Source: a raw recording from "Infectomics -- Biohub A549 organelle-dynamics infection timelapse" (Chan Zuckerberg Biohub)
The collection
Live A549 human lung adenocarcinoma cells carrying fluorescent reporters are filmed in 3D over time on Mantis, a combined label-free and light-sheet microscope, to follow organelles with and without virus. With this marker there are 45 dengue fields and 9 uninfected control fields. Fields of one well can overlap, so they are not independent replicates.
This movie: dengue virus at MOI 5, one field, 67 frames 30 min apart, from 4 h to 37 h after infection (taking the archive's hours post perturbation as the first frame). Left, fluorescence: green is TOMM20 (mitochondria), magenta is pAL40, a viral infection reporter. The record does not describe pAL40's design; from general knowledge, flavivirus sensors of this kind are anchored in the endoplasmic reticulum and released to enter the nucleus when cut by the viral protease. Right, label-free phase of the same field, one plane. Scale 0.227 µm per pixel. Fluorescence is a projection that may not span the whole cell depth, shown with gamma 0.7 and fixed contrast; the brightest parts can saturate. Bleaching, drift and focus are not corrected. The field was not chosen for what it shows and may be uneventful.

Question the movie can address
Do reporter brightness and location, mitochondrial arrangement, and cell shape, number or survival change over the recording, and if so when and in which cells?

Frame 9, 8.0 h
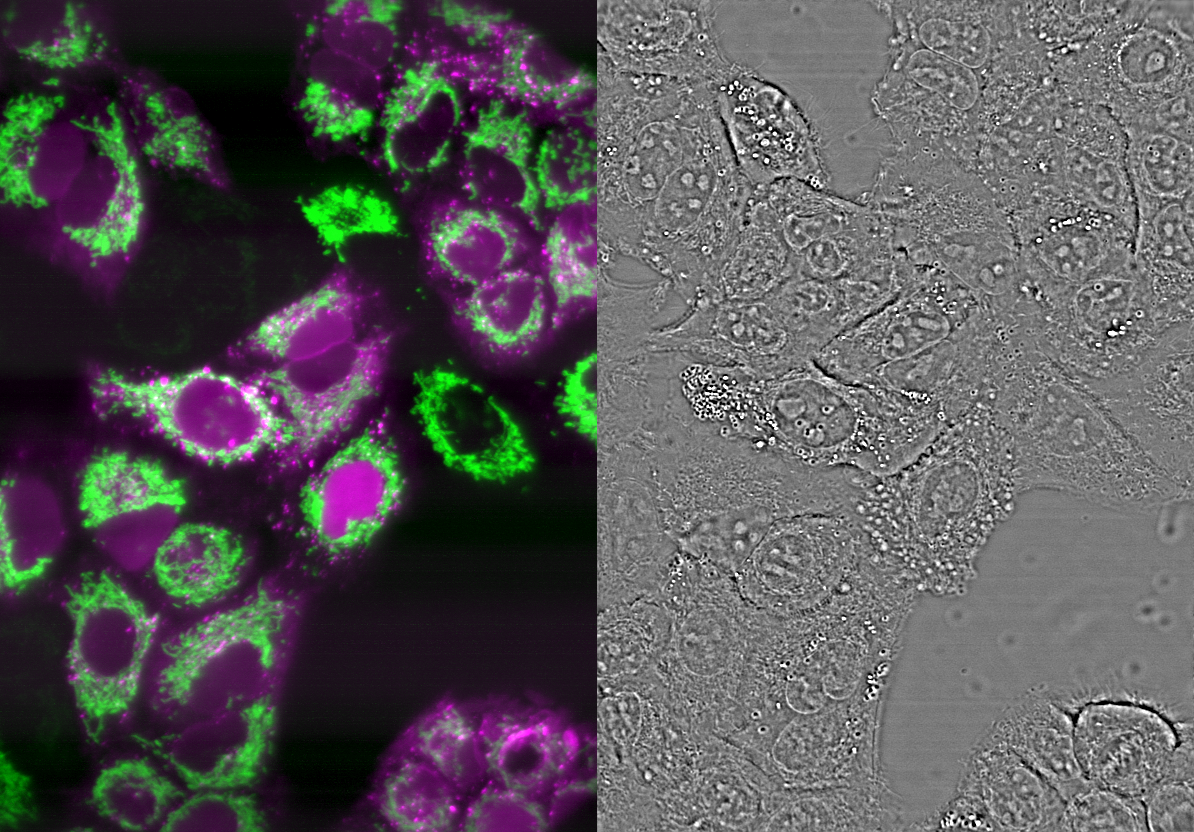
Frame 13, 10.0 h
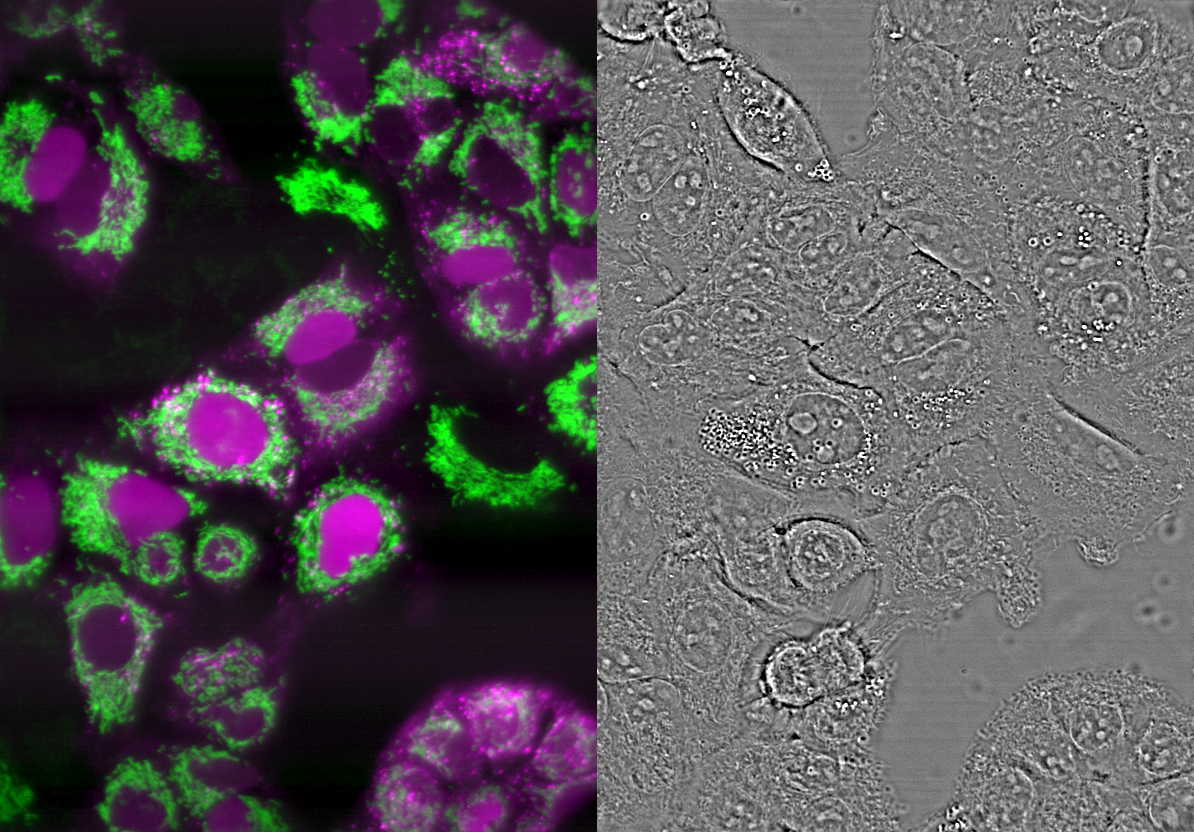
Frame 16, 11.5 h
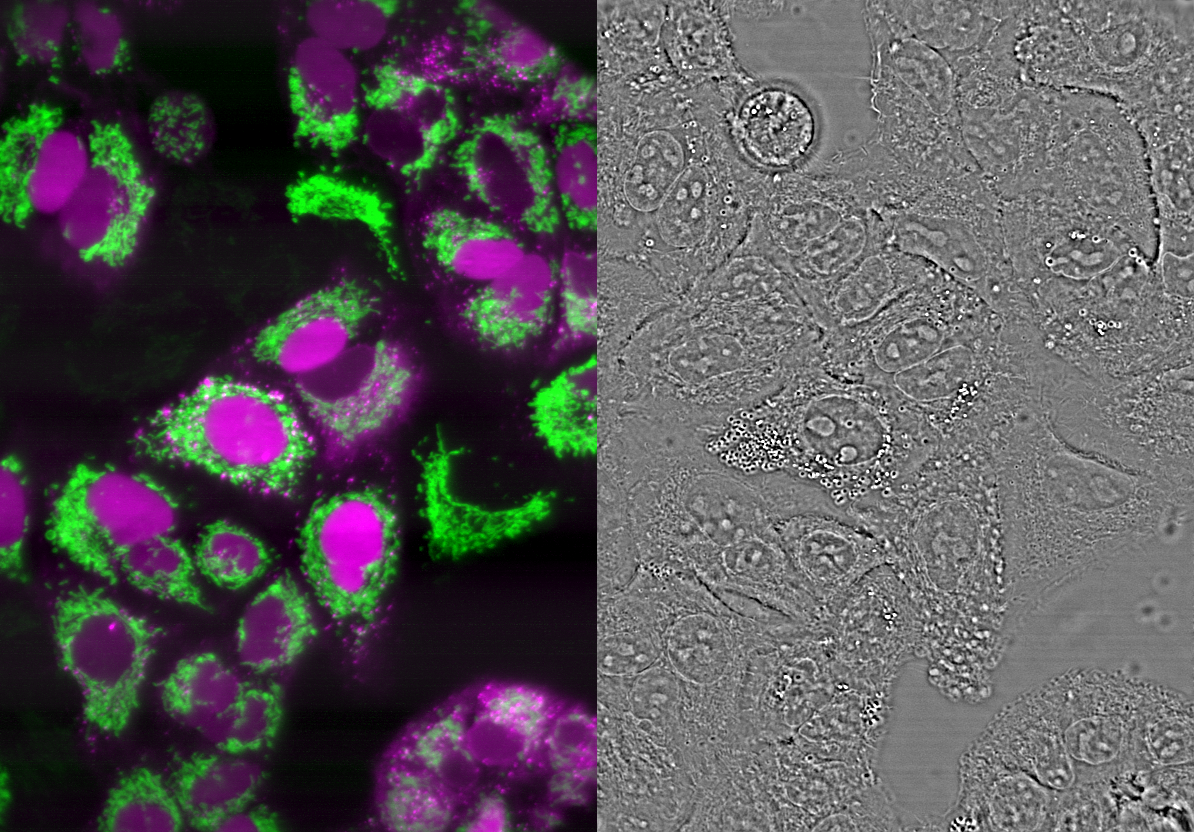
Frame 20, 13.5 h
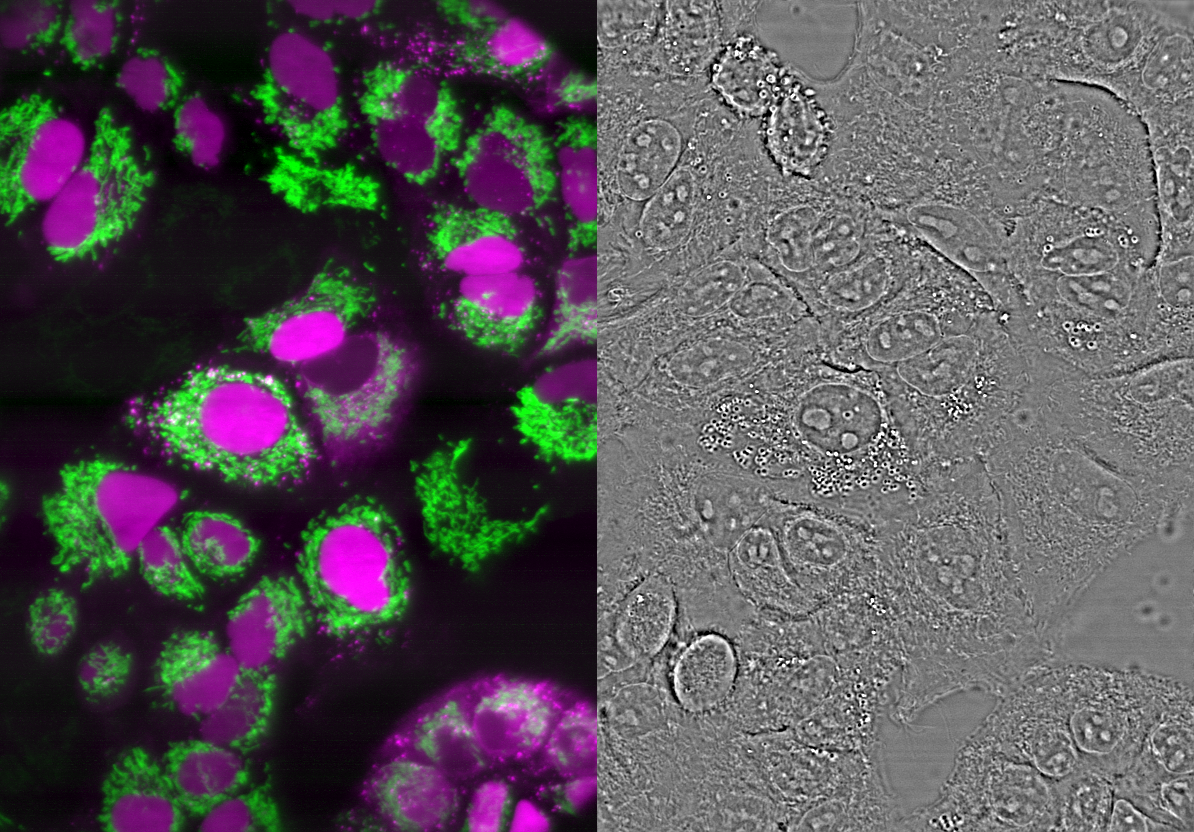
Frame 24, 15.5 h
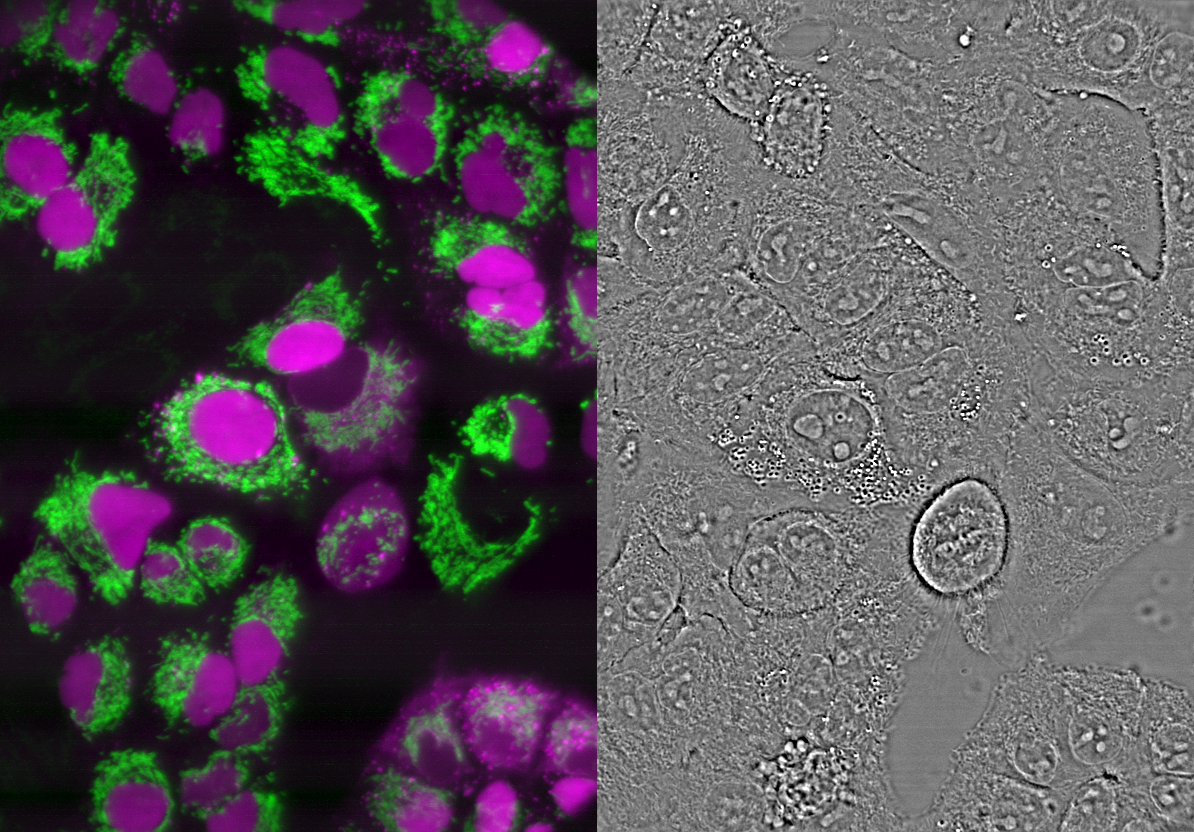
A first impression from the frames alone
A lineage keeps pAL40 out of the nucleus for the whole movie while its apposed partner converts fully. Seen: two cells share a tight nuclear border at 4 h, so they may be sisters. One fills its nucleus from about 10 h and dies by 27.5 h. The other stays dark, divides at about 18 h, and both daughters keep nuclei darker than their cytoplasm to 37 h, with threaded mitochondria and no death. Inference: the whole lineage may have escaped infection, restricted it, or cleared incoming genomes. Expression is only moderate, so substrate excess is a weaker explanation here than in the brightest cells.

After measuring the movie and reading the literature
Some cells and their daughters escape reporter conversion
In a dengue-exposed dish where most cells light up their nuclei as a sign of infection, one cell and both its daughters never do over 33 hours although the cell touching them does and dies; a few similar cells were seen in other wells, most likely because they were not productively infected, which was not tested directly.

What cannot be told comes first: no viral antigen, viral RNA or interferon signal was measured, and whether sisters agree more than chance was not tested. The film shows reporter location, division and survival only.

Within that limit the observation holds. Most reporter-expressing cells of this field fill their nuclei between about 6 and 16 h. Two cells touch at 4 h. The upper one passes a nuclear/cytoplasmic ratio of 1 at about 9 h, reaches about 8 at 13 h, and collapses between 27.0 and 27.5 h. The lower one stays near 0.5-0.7, rounds at 17.5 h and divides by 18 h; its daughters stay at 0.50-0.74 by hand regions to 37 h, alive and with threaded mitochondria. An automatic ring read higher, with daughter 1 at 0.80-0.94 for much of 27-36 h and daughter 2 contaminated by neighbours. A uniform measure at 37 h gives 0.55 and 0.76, against at most 0.68 in 14 uninfected cells and at least 10 in seven filled cells of this field.

Similar cells occur in two of three other infected wells; the B3 candidate is ambiguous. Four dark mothers were followed through division: one here, two in B4, one in A4. Seven of eight daughters measure 0.49-0.80 at 37 h. Two of these seven read 1.27 and 0.90 with hand regions, so the ratio is sensitive to sampling. The eighth, in B4, rises from 0.71 at about 29 h to 1.6 at 37 h while its sister does not. In that one lineage darkness was not permanent and the sensor still responded.

The plainest cause, inferred, is that these cells were not productively infected: missed by the inoculum or stopped early. Roughly one dark cell in ten by eye would suit an effective dose below the nominal 5. Interferon is a credible contributor, since Schmid and colleagues found stochastic protection in dengue-infected A549 cells (PMC4697809). Genome clearance cannot be separated. A defective sensor in this clone remains possible. Substrate excess is unlikely for this pair, which began with similar levels, but is open for the two bright lower-right cells.

Projection is an unlikely source: filled and dark nuclei touch in the same frames, and the dark ones persist through division. Two parts of the first interpretation go beyond the film. Sisterhood of the starting pair is unknown, and dark daughters of a dark mother are what simple non-infection predicts.

No paper accompanies the record. A similar sensor in U2OS cells turns nuclear from about 8 h and stays out of mock nuclei (PMC9640912). What is left as new is the tracked unconverted lineages, a modest addition.

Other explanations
Interferon or other antiviral restriction (about 25%, within the 75%): heterogeneous stochastic protection is published for A549; nothing here measures it. The partner converts at about 9 h, early for paracrine protection (inference).
Clearance of incoming genomes (about 5%, within the 75%): no transient nuclear rise seen, but clearance before protease activity would be invisible.
Uncleavable or non-importing reporter in this clone (about 15%): untested in this lineage; argued against only in the one B4 lineage with a late-converting daughter.
Substrate excess (about 5%): partner and dark cell start at similar cytoplasmic levels (0.58, 0.60), and lineage signal falls about fourfold without conversion. It is not argued against in the two bright lower-right cells.
Projection or display artefact (under 3%): a nucleus outside the projected depth would look dark, but dark nuclei here are outlined, touch filled ones in the same frames, and persist through 67 frames and a division. Projection of cytoplasm over the nucleus can only raise N/C toward 1. Gamma and saturation were checked.
Heritable resistance (about 5%): 7 of 8 concordant dark daughters is also what uninfected mothers predict; 1 of 4 sister pairs diverged.

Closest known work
Nearest: PMC4697809 (opened in passages), Schmid et al. 2015. Same: dengue in A549, live imaging at 30 or 60 min to 72 h, cell-to-cell heterogeneity, protected cells, second-round infection. Differs: reporter virus and interferon reporters; the passages read do not treat daughter cells or a protease sensor.
PMC9640912 (opened in passages), FlavER in U2OS, dengue MOI 10, 20 h: sensor turns nuclear from about 8 h, half-maximum about 14 h; mock cells show no rise. Non-converting lineages not reported in the passages read.
PMC12336820 (opened in passages): cleavage-site sequence changes nuclear entry timing in dengue-infected U2OS.
PMC5697845 (abstract only): NS3-dependent Cre sensor.
PMC7039541: not available.
Left as new: only the tracked, unconverted lineages with a protease sensor, a small descriptive addition.

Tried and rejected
Ring estimate of cytoplasm in main: contaminated for daughter 2. Hand regions at 37 h gave 1.27 for one B4 centre daughter and 0.90 for one A4 daughter; the uniform measure gave 0.70 and 0.80, so these depend on where cytoplasm is sampled. One control read 1.44 by hand but 0.68 uniformly. B3's cell was 1.6 by hand and 1.18 uniformly and is not counted as a clear repeat. Darkness as a fixed family trait: rejected as a rule by the B4 late daughter. Field-mean red: not informative on infection. Sisterhood of the starting pair: not testable, as any division preceded the film. Filled-cell sister pairs were not scored systematically. Links across frames are by eye.

